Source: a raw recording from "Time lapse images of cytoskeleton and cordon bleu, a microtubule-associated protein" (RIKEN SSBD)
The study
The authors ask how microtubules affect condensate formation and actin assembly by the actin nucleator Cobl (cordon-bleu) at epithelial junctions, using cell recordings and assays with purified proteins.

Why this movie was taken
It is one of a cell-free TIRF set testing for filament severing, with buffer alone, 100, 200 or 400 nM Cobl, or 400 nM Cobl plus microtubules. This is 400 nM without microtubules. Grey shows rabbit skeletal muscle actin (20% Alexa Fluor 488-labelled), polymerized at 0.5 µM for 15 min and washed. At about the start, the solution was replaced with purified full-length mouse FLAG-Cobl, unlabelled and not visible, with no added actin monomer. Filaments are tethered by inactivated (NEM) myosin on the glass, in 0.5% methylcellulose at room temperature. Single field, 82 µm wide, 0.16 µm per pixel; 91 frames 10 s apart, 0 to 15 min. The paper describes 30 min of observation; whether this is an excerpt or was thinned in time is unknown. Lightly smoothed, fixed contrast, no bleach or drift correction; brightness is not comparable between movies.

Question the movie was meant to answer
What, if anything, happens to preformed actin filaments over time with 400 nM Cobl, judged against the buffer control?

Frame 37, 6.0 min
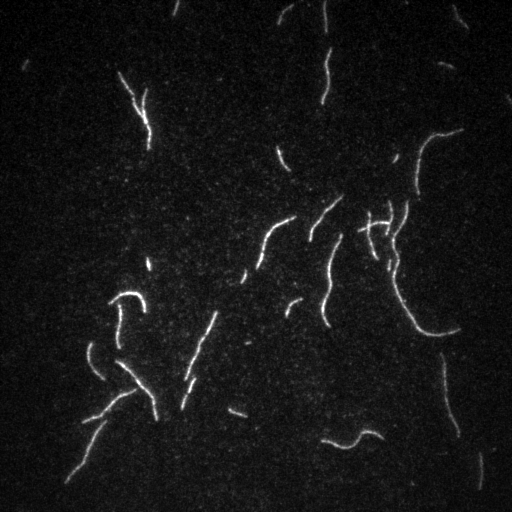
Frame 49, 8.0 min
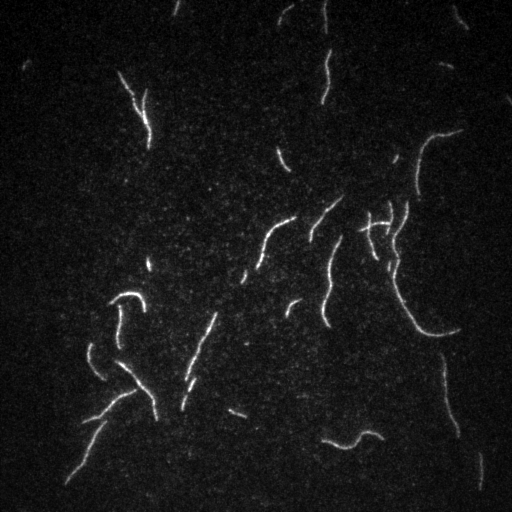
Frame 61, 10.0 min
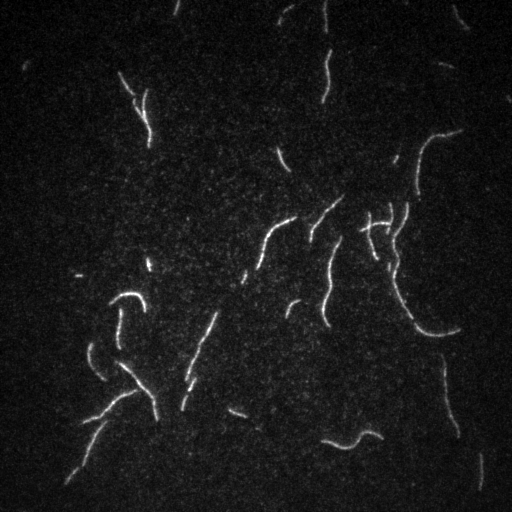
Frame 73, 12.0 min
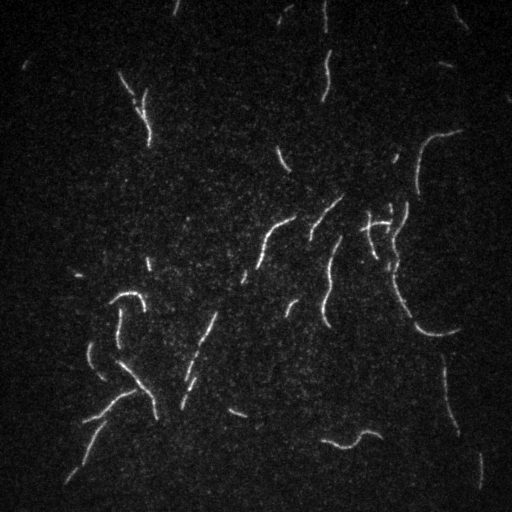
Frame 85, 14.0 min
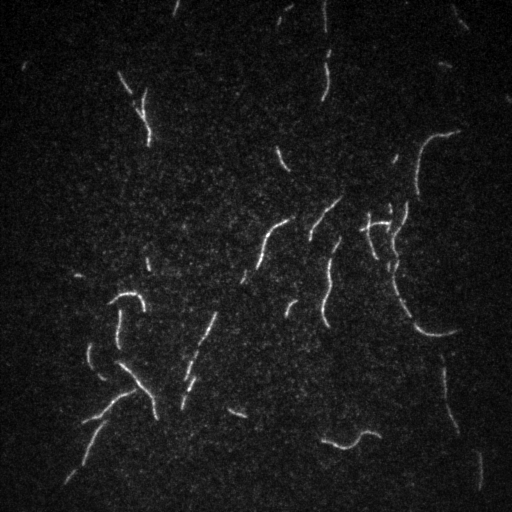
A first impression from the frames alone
Breaks repeat on the same filaments while comparably long filaments stay whole. In the frames, several filaments break more than once within a few microns and often within a few minutes. The in-line pair ends as a row of short dashes, the longest filament gains three gaps near one another, and the forked arm and the right-margin filament each have two interrupted sites. Meanwhile the large curved filament at the upper right, the wavy filament at the lower middle and most of the crossing lower-left filaments stay continuous for 15 min. My notes called the breaks rare independent events; clustering would weaken that. Possible causes (inference) are Cobl spreading cooperatively along a filament, a first cut exposing ends or strain that promote the next, or filament-to-filament differences in age, labelling or tethering. About eighteen events are too few to exclude chance.

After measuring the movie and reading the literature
Actin breaks look random along filaments
Actin filaments exposed to the protein Cobl do break, some more than once, but in this one field the 24 breaks counted are spread among filaments about as chance and length predict, so clustering is not shown, although a weak effect cannot be ruled out.

The test against random placement came out against the claimed clustering. Two tests the claim needs could not be run: labelled Cobl, and replicate fields at 400 nM. The buffer control could not be scored by this method because its filaments move.

What is seen: with 400 nM Cobl, preformed actin filaments lying still on the glass develop gaps that mostly widen. Among 30 traced filaments (257 um), 24 breaks fall on 16, from 5.5 min on. Some filaments break two to four times, so the first reader saw real events. Drift is below 0.6 pixel.

Is this more than length and luck? Random placement predicts 15.6 broken filaments (16 seen), 12.5 same-filament pairs (13), 3.3 pairs within 2.5 um (3), 1.8 close in space and time (1) and 4.3 unbroken filaments over 7 um (5). Already-broken filaments attract no extra breaks, 8 against 9.1. The named filaments carry 13 of 24 against 7.3 expected, but they were chosen for having many; random sets match this in 87% of draws. Single breaks on 11 other filaments, including three in the lower-left group, were underweighted. The 200 nM movie agrees: 11 breaks on 9 filaments, 9.1 expected.

Some measurements lean the other way. With a looser threshold (0.55), same-filament pairs rise to 24 against 14.6 (P=0.06), and pooled with 200 nM to 31 against 17.9 (P=0.03, uncorrected). At 400 nM the excess sits on the longest filament, 6 against 3.3 (P=0.11); without it nothing remains. At least one of its extra late gaps looks real, while the same threshold also gives 3 events in the microtubule movie. Close pairs are never in excess. So local promotion of four times or more is unlikely, but twofold promotion (power 23%) and moderate differences between filaments (power 40% at CV 1) stay open.

Untested or inferred: that Cobl makes the cuts. Detected breaks per 100 um were 10.4, 3.7 and 1.5 at 400, 200 and 100 nM and none with microtubules, one field each. Severing by a Cobl fragment is already in print (PMC4559358); cooperative binding that leads to severing is known for cofilin (PMC10949937).

A side observation, outside the claim, is that visible breaks accelerate with time, with several ordinary explanations.

The source paper could not be opened; its record has no results text. The breaks are real; the clustered pattern is not shown.

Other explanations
1. Cobl spreads, or a first cut promotes the next nearby. For: two upper in-line breaks within 2 um and about 0.2 min. Against: 1 pair within 2.5 um and 3 min vs 1.8 expected; no excess at any threshold; no excess on already-broken filaments. Fourfold or more unlikely; twofold untested in effect. About 8%.
2. Filaments differ in age, labelling, bundling or tethering. For: the longest filament's 6 vs 3.3 breaks and the pair excess at 0.55; brightness steps in the in-line pair suggest bundles that hide first cuts (inferred). Against: chi2 P=0.44, no brightness correlation, repeat filaments not in excess. About 17%.
3. Fading of thin stretches read as gaps. For: threshold-dependent counts; weak late dips (residual >0.4). Against: most gaps widen and the microtubule movie gives 0 at 0.35 and 0.45, though 3 at 0.55, so loose-threshold events are partly noise. Explains a few events, not the main set.
4. Light damage. No relation to background or position (rough proxy), none with microtubules; exposure unknown. Low, not excluded.

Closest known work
PMC4559358 (opened), nearest on Cobl: states that a WH2-containing C-terminal fragment of human Cobl severs filaments in vitro, citing Husson et al. 2011 (not opened). Same: Cobl severing. Differs: in the passages read, nothing on where breaks fall.
PMC10949937 (opened at passages), nearest on cooperativity: cofilin binds in clusters, severs at their boundaries, and raises initiation on a bundled neighbour. Differs: other protein, labelled and measured; no such sign here.
PMC7961102 (abstract only): severing at cofilin boundaries.
Left as new: nothing established. A random-looking break pattern with Cobl in one field is a null result.

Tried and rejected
Drift and saturation: too small to matter. Processing: the movie is lightly smoothed, uncorrected for bleaching and possibly an excerpt or thinned. Smoothing hides narrow gaps and merges neighbouring ones; fading can create weak late dips; thinning or excerpting would change times, not positions, and cannot make widening gaps. It could weaken evidence for breaks very close together. It is single-plane TIRF, so no projection is known. Thresholds 0.35-0.65 all run through the placement test; only looser ones hint at clustering, and dropping the longest filament removes it in the 400 nM movie. Merging the in-line pair and the fork: no change. Automatic tracing: agrees. Buffer detector count (17) discarded: filaments swing off their lines. Microtubule movie as usable negative: 0 at 0.35 and 0.45, 3 at 0.55. First detection script failed, rerun as a check.

